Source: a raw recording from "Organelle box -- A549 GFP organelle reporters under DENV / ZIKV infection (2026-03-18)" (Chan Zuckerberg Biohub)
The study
Live A549 human lung adenocarcinoma cells, each well carrying one GFP-tagged organelle marker, were imaged every 6 h on a spinning-disk confocal, as two uninfected replicate wells, Dengue-virus-infected or Zika-virus-infected. The collection allows organelle reporters to be compared across these conditions.

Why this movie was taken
It is one field of uninfected control well A6, one of 18 uninfected fields (wells A6 and B6) with this marker; 9 Dengue and 9 Zika fields share its layout and fixed contrast. Left panel: GFP-tagged RAB11A, a marker for recycling endosomes, as a maximum projection that may not span the cells' whole depth, reduced in size and shown with gamma 0.7; the brightest parts can saturate. Right panel: label-free phase of the same field, one plane, reconstructed from brightfield. There are 4 frames, at 0, 6, 12 and 18 h after the first; 0.353 µm per pixel. No virus was given to this well; filming began a few hours after virus was added to the infected wells. Cells can move, divide or detach unseen between frames. Bleaching, drift and focus are uncorrected, and fields of one well may overlap. Predicted nucleus and membrane channels are not shown.

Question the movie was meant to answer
How do RAB11A signal and cell appearance compare over 18 h without infection, as a reference for infected wells?

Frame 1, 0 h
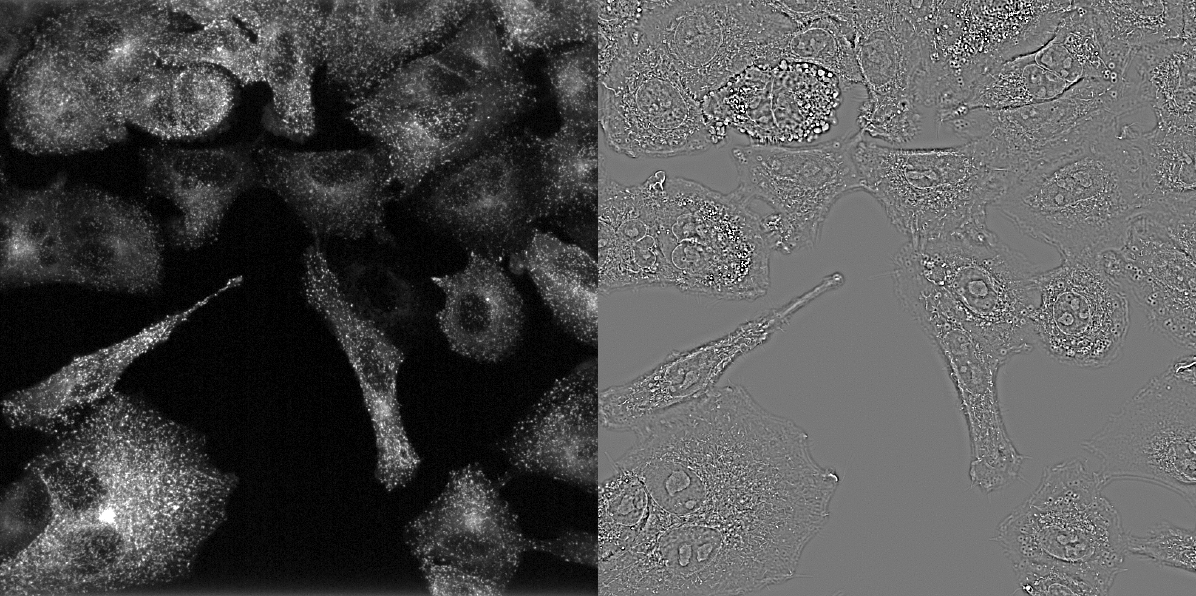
These A549 lung carcinoma cells are sorting membrane proteins they have taken up and sending many back to the surface, a route the GFP-RAB11A reporter makes visible. RAB11A is a small GTPase: in its GTP-bound form it sits on recycling endosomes and recruits effectors such as the FIP proteins and myosin V, which help move cargo like transferrin receptor and integrins. In many cells, these endosomes gather near the centrosome and send carriers outward along microtubules. This uninfected well shows how that pool varies over 18 h without Dengue or Zika virus.

At the start the pathway looks well populated. RAB11A marks many discrete puncta through the cytoplasm, out to cell margins and the ends of elongated cells, while nuclei are mostly dark. Several cells also concentrate it beside the nucleus, most strikingly the large, spread cell with apparently more than one nucleus, probably at a pericentrosomal recycling compartment. Reporter level differs greatly: the cell alongside the central elongated one is plain in phase but almost dark for RAB11A, so brightness partly reflects expression. The cells are mostly flat and attached, with open space for migration. One is packed with refractile granules or vacuoles, so stressed-looking cells can occur without virus.

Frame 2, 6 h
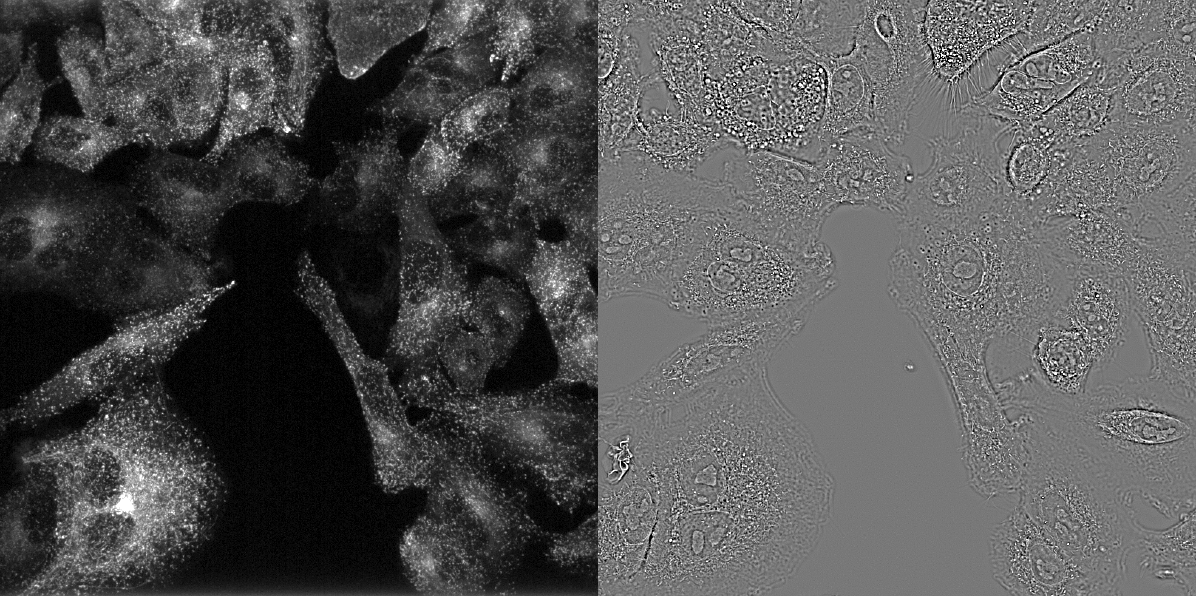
Over these 6 h the cells have migrated and spread while keeping their recycling pathway organised, and open ground falls from about 29% to 20% of the field. Much of it is filled behind the central elongated cell, where brightly RAB11A-positive cells now sit; that cell's own margin on the gap has hardly moved. The round cell nearby has given way to two adjoining cells, each with a perinuclear RAB11A focus; they are possibly daughters, though a neighbour could have moved in. The pair on the left has spread into a broad sheet, its front advancing about 20 µm to the tip of the long, slender cell. Its RAB11A is dimmer while the large cell's is not, so thinning as it spreads explains this better than bleaching.

RAB11A remains punctate out to the margins, and the large binucleate cell keeps its intense cluster beside and between the nuclei, supporting a stable, probably pericentrosomal compartment. Short RAB11A-positive lines run into one drawn-out corner of that cell, as tubules or as folded membrane. The nearly dark cell beside the elongated one stays dark, consistent with persistently low expression. At the top, a cell bears fine retraction fibres along a sharp edge, so it has pulled back, through migration or perhaps early rounding. The vacuole-packed cell still survives, attached, without virus.

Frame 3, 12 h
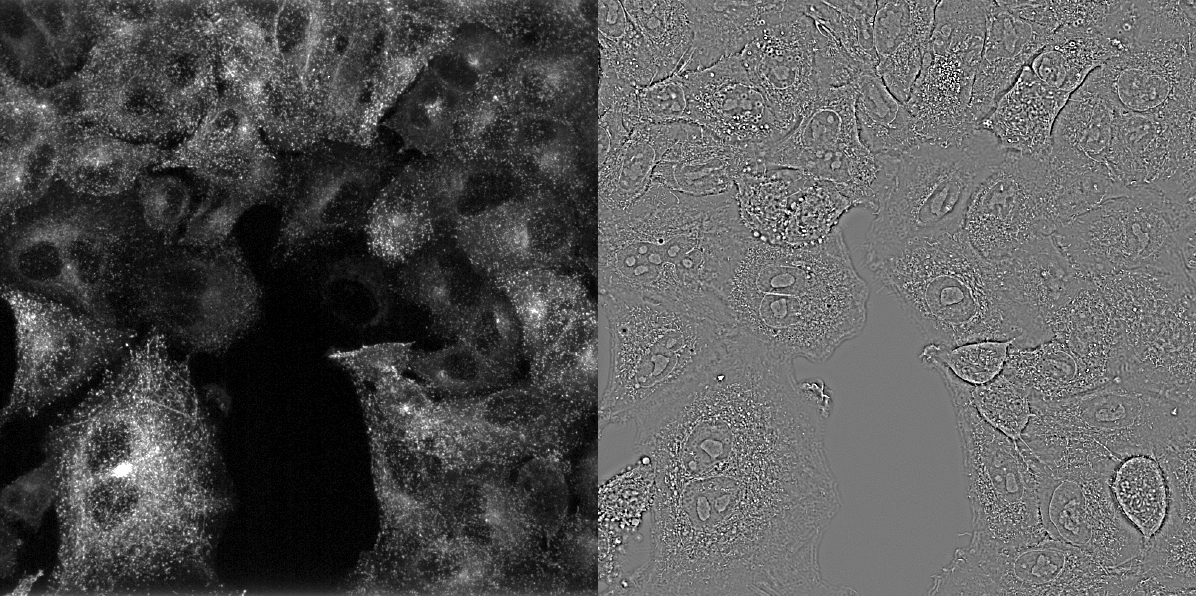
The cells keep remodelling their shape and contacts while their recycling pathway stays organised; open ground is down to about 11%. The central elongated cell has lost its long form. Two compact, refractile cells now adjoin at that edge of the gap, one with a RAB11A-bright tip: they could be its daughters, or the same cell pulled in beside a neighbour, with recycling membrane dense in a retracting tail, but 6 h hides the path. The slender cell has also withdrawn its tip, or been replaced by the broader cell now beside the large one. The dim sheet's leading cell, itself binucleate, advances into the opening it left.

Stressed-looking shapes prove changeable without virus. Where the vacuole-packed cell lay, a flatter cell with two clear nuclei and fewer granules now sits, probably the same cell recovered, while a different, dimmer pair just below has become refractile. The ground left by the cell with retraction fibres is covered again.

The large binucleate cell keeps its cluster between the nuclei, and longer RAB11A-positive lines, one about 20 µm, cross its upper part and meet its margin. They may be tubular recycling endosomes or carriers aligned along microtubules, but membrane folds, an overlapping edge or closely spaced puncta could look the same. The nearly dark cell stays dark. A rounded cell at lower right, with weak, diffuse RAB11A, could be preparing to divide or losing adhesion.

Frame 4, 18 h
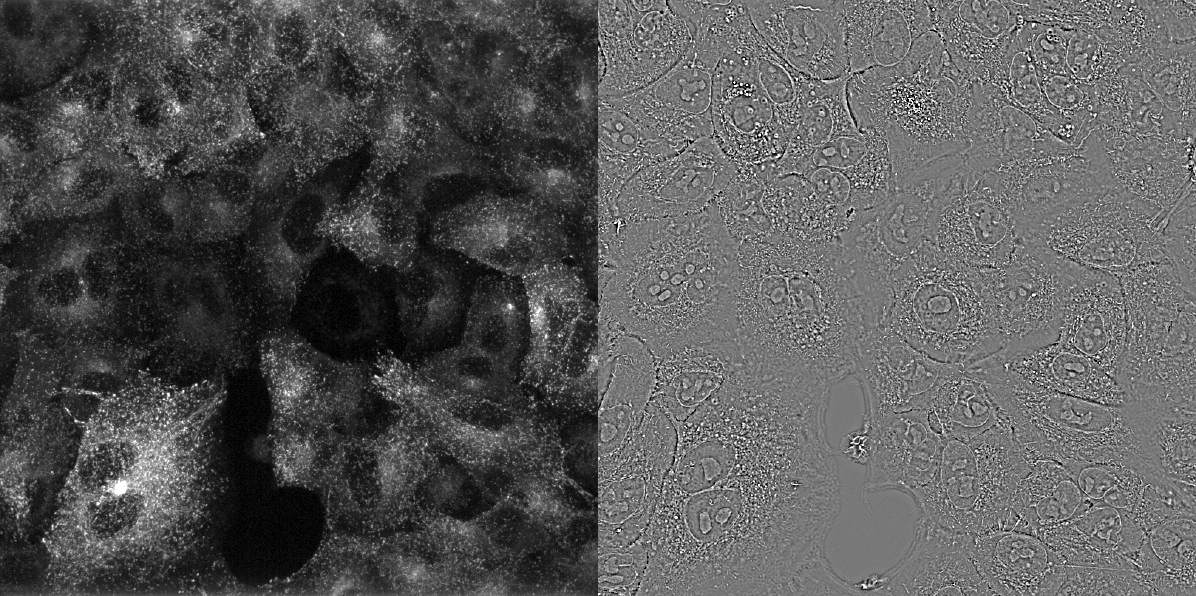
Without virus, the cells have nearly closed the open ground, which falls from about 11% to 3% of the field. The advance is one-sided: the RAB11A-bright cells on the right have moved their margin roughly 35 µm into the gap, while the large cell's facing margin has hardly moved. The two compact cells that held the right-hand edge are no longer recognisable, and flat cells with several nuclei lie there. Higher up, the dim left-hand cells meet those opposite, leaving two small pockets divided by a thin strand and a refractile fragment. The smooth, concave pocket edges suggest tension along the cell margins, perhaps from contractile actin, which is unlabelled here.

The large cell, with two clear nuclei, keeps its intense cluster between them, so its probable pericentrosomal compartment has persisted throughout; in other A549 cells GFP-RAB11A gathers at the microtubule-organising centre (PMC5599730). Its fine RAB11A-positive lines now run toward the upper corner facing the gap. They fit tubules or carriers on microtubules, but this end of the cell has drawn back, so folded membrane in a retracting corner fits as well. On the opposite side, thin RAB11A-positive strands reach over or beside a neighbour; they are probably retraction fibres.

The nearly dark cell remains well spread and dark, again favouring low expression. The refractile pair near the top has flattened. The rounded cell at lower right is gone, and adjoining flat cells lie near its position. Division is possible, but the frames cannot exclude respreading or migration.

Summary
RAB11A helps recycling endosomes return internalised membrane proteins, including adhesion receptors in other cells, to the surface. Here GFP-RAB11A marks puncta throughout most cells, sometimes with a denser cluster beside the nucleus. At 0 h, cells surround a broad open space; open ground then falls from about 29% of the field to 20%, 11% and 3%. By 6 h, RAB11A-bright cells fill ground to its right and the left-hand pair has spread. By 12 h, the central elongated cell is no longer recognisable, two compact cells, one with a RAB11A-bright tip, adjoin at that edge, and the left sheet has advanced. By 18 h the right-hand margin has moved in roughly 35 µm and only two small pockets remain. Spreading and migration explain much of this closure; division probably adds cells but was not seen. The large binucleate cell keeps an intense, probably pericentrosomal cluster throughout and shows fine RAB11A-positive lines, short at 6 h and longer at 12 and 18 h. The recycling compartment thus kept its broad organisation during extensive reshaping, although the movie does not measure recycling itself.

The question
Partly answered. Without infection, RAB11A stays punctate at all four times, with perinuclear clusters in some cells and large differences in reporter level. Cell cover rises from 0 to 18 h, so total field signal would mix cell number and spreading with RAB11A level. Average signal within cells falls about 11%, though the large cell stays bright; thinning, focus, bleaching or a changing mix of cells could contribute. In three other uninfected fields checked the fall was 13 to 19%, and in one Dengue and one Zika field 15% and 7%, so such a fall does not mark infection. All four uninfected fields also went from roughly 30 to 36% open ground to 5% or less. Refractile or vacuole-packed cells (0, 6 and 12 h) and compact or rounded cells (6 and 12 h) occur without virus and give way to flat cells, so neither alone indicates infection. These few fields, sampled every 6 h, cannot define the normal range or show an infection effect; per-cell comparison across all fields is needed.

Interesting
1. The binucleate cell keeps one dominant RAB11A cluster beside or between its nuclei from 0 to 18 h. Its centrosomes may be grouped there, organising a shared recycling compartment; GFP-RAB11A gathers at the microtubule-organising centre in other A549 cells (PMC5599730). The persistence is clear, the cause a guess, and the saturated core hides changes in amount. Pericentrin staining, with a transferrin pulse-chase, would test it.

2. That cell contains RAB11A-positive lines, short in one corner at 6 h, longer at 12 h, and by 18 h directed toward the corner facing the gap. They could be tubules or carriers on microtubules, or membrane folds in corners that are drawing back; the margin they point along barely advanced. I am moderately confident of the lines, less of their nature. Imaging every second with tubulin and plasma-membrane dyes, before and after nocodazole, would separate these.

3. Smooth, concave margins border the gap at all four times, often spanning between attached corners. Contractile actin arcs may bear tension between adhesions and help closure, though crawling could suffice; in other epithelia concave edges favour purse-string movement and convex edges crawling (PMC12527913). The shape is clear, the mechanism uncertain. Actin and paxillin imaging, laser cutting of the edge and myosin II inhibition would separate these.

